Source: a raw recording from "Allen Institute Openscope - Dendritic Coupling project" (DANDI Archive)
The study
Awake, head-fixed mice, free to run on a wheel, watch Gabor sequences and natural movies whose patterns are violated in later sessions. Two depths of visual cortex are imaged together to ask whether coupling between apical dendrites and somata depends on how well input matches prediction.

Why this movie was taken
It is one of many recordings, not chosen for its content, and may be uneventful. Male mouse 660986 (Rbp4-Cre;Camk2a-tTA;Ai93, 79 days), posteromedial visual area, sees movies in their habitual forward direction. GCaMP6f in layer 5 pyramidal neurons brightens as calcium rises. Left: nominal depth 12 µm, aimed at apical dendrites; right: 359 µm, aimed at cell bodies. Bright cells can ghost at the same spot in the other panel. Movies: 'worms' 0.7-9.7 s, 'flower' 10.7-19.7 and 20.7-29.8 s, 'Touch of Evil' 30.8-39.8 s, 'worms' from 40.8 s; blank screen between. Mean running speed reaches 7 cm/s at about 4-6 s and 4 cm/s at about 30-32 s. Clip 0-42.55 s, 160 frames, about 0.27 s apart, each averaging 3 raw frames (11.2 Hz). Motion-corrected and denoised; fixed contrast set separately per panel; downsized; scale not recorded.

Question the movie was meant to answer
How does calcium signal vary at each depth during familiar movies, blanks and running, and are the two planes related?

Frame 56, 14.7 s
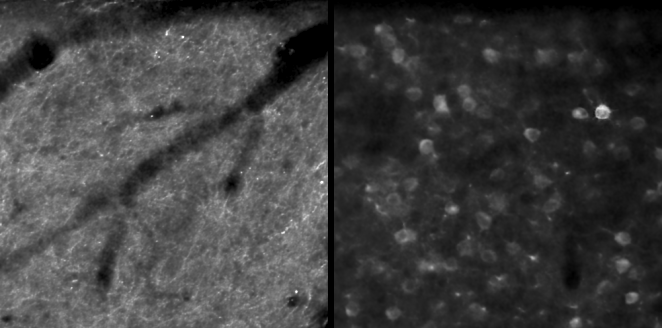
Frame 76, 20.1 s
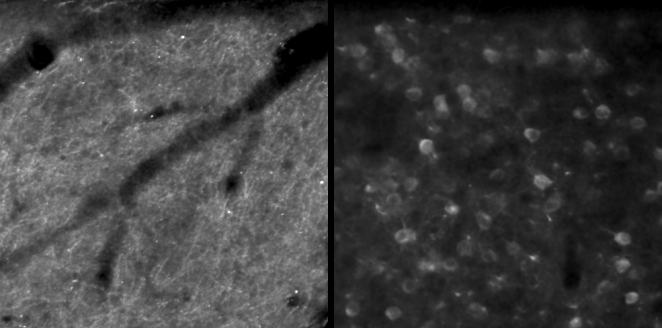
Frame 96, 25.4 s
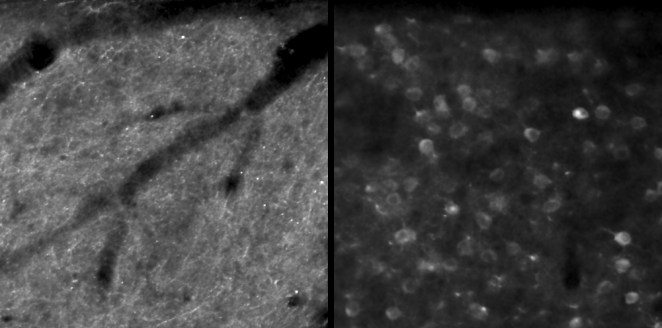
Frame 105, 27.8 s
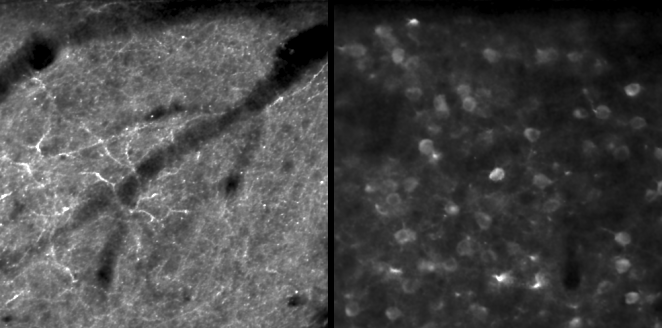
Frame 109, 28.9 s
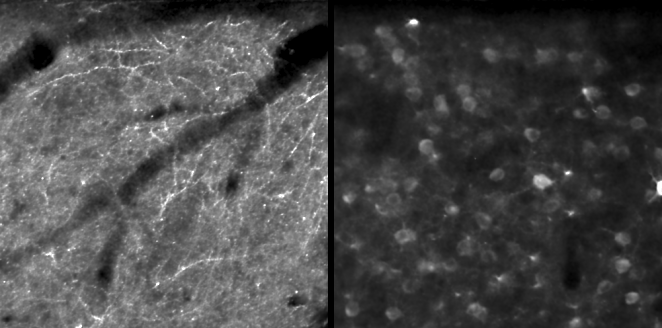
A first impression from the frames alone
Two layer 5 somata fire at nearly the same phase of both 'flower' showings, though the rest of the population differs. The notes never align the two 'flower' showings (starts 10.7 and 20.7 s). In the first, the left cell of the upper-right pair rises at about 14.7 s and is brilliant at 15.0 s, about 4.0-4.3 s into the movie. In the second, the bright upper-right soma at 24.6-25.4 s appears to be the same cell, about 3.9 s in. The small soma near saturation at 16.3-17.7 s (5.6-7.0 s in) brightens again, more weakly, by 26.5 s (5.8 s in) and is dimmer by 27.8 s. Such repeats could be responses to particular movie content, hidden by looking only at onsets. Limits: two repeats, identity judged by position, and the left cell also fires at 38.0 s in another movie, so chance is possible. The soma at 13.1 s and the right cell of the pair at 14.5 s do not visibly repeat.

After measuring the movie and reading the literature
One deep cell answers one movie moment
In one mouse, a single deep-layer visual nerve cell lit up about four seconds into the same flower movie at all four showings we could examine, over 12 days, which suggests, but does not prove, that it answers one moment of that movie.

Two layer 5 somata were said to fire at the same phase of both flower showings. They do. The left cell of the upper-right pair is one unmoved cell, half-risen 4.11 s into the first flower and 3.91 s into the second. The small soma rises at 5.24 and 5.13 s, more weakly the second time. Two repeats alone are weak evidence: shifting the traces gives p of 0.056 and 0.08-0.19.

The same patch of cortex appears in two other clips of this mouse, one and 12 days later, registering well around the left cell at planes nominally 16-18 um shallower. There the left cell half-rises 3.81 s and 3.88 s into flower. That is 4 of 4 flower showings, two of which played no part in choosing it, against 0 of 8 full showings of other movies in the same time window. The four-showing shift test gives p 0.0012, but it includes the two selecting showings; days 80 and 91 tested singly give only 0.088 and 0.147. The cell also has events that do not repeat, at 6.62 s on day 79 and 1.53 s on day 91, and fires near 7.1-7.4 s of Touch of Evil in two of three showings on days 79-80.

The small soma does not hold up beyond this clip: in its window there is almost nothing on day 80 or 91, where only a thin process is in plane. 

The rest of the population is not wholly different. With overlapping regions merged and both named cells removed, 60 regions still match best at zero lag between the two flowers, and 0 of 5 cross-movie pairs do. Across days, same-movie matching is mostly but not always best at zero lag. In two other mice, no movie-specific repeat was shown: one had few active cells, and one that was running matched across different movies.

The best explanation for the left cell, at about 0.9, is a sparse response locked to the movie. That it is the picture content rather than an eye or pupil change evoked by the movie is untested, as is the image feature. Frame averaging and denoising limit timing but cannot make separate showings agree; unseen showings in the full sessions could lower the count.

The kind is known. V1 layer 2/3 cells have episodes fixed in time with changing gain (PMC8397750); movie responses drift, layer 5 included (PMC8397766); nearly all AM-PM units have movie-fields (PMC10619982). Neither the record nor any paper found reports this case. What is left as new is one PM layer 5 cell holding an episode for 12 days.

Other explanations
Chance: weak to exclude from this clip alone (shift p 0.056 for the left cell, 0.08-0.19 for the small soma), less likely after days 80 and 91. About 0.07 for the left cell, 0.45 for the small soma: 5.0-6.2 s into flower it reaches only 0.13 on day 80 and 0.03 on day 91, and its day-80 events (1.6 s into the clip, 6.09 s into flower, 2.07 s into Touch of Evil) come from a thin process at that spot because its body is out of plane.
Clip-onset timing or an internal 10-s rhythm: predicts the same phase in other movies; seen in 0 of 8 other showings, though a small rise (0.13) does occur about 3.9 s into Touch of Evil on day 91. About 0.03. Such non-specific locking does occur in mouse 655580, where worms x Touch of Evil match at zero lag.
Movie-evoked eye movement, pupil or arousal: untested, not testable here. Would still be movie-locked but indirect; about 0.1-0.15 of the movie-locked probability.
Running: near zero at the flower events on days 79 and 80 and 1-2 cm/s on day 91.
Wrong cell, crosstalk or motion: unlikely. Position is fixed, local registration r 0.84-0.86. The later planes are nominally 16-18 um shallower, so on those days the signal is from its upper soma or dendrite base; identity is inferred. The faint matching spot in the superficial panel fits a ghost of this soma.
Processing: averaging 3 raw frames limits timing to about 0.27 s, and denoising may smear it or spread signal to neighbours; neither can create a match between separate showings on separate days. Short excerpts are the main limit: other flower showings in the sessions were not seen, so selective excerpting could flatter the 4 of 4.

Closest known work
Nearest: PMC8397750 (opened, passages): V1 L2/3, GCaMP6s, repeated movie clips over weeks; responses are sparse episodes 'stable in time but unstable in gain', varying separately within one neuron. Same: fixed-phase episodes with variable presence. Differs: V1 L2/3 rather than PM L5; 30 trials a session rather than 1-2. What is left as new is only the area and layer, in one cell.
PMC8397766 (opened, passages): natural-movie responses drift over weeks in V1 L2/3, L4 and L5, with no difference between layers; eye controls made. Same: L5, movies, weeks. Differs: V1; emphasis on drift.
PMC10619982 (opened, passages): 97% of AM-PM units are movie-tuned, with 'movie-fields'. Same: PM. Differs: spikes; layer and tracking over days not covered in the passages read.
PMC6974354 (abstract only): L5 soma-tuft coupling, not movies.

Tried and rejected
Measurements against or neutral: two-showing shift tests too weak; days 80 and 91 not significant singly (p 0.088, 0.147); left cell has non-repeating events at 6.62 s (day 79) and 1.53 s (day 91) and misses Touch of Evil showings; its three-showing Touch of Evil test is p 0.24; small soma fails on days 80 and 91; flower 1 x day-80 flower is best at lag 1, p 0.088, and one mismatched pair (day-79 Touch of Evil x day-80 flower) peaks at zero lag. Other mice: 647715 had 12 ROIs and no repeat in 3 Touch of Evil pairs; 655580, running, matched across different movies too. The right cell of the pair fires at 3.71 s in flower 1 and 3.29 s on day 80 but not in flower 2 or on day 91. The first script failed on an import.

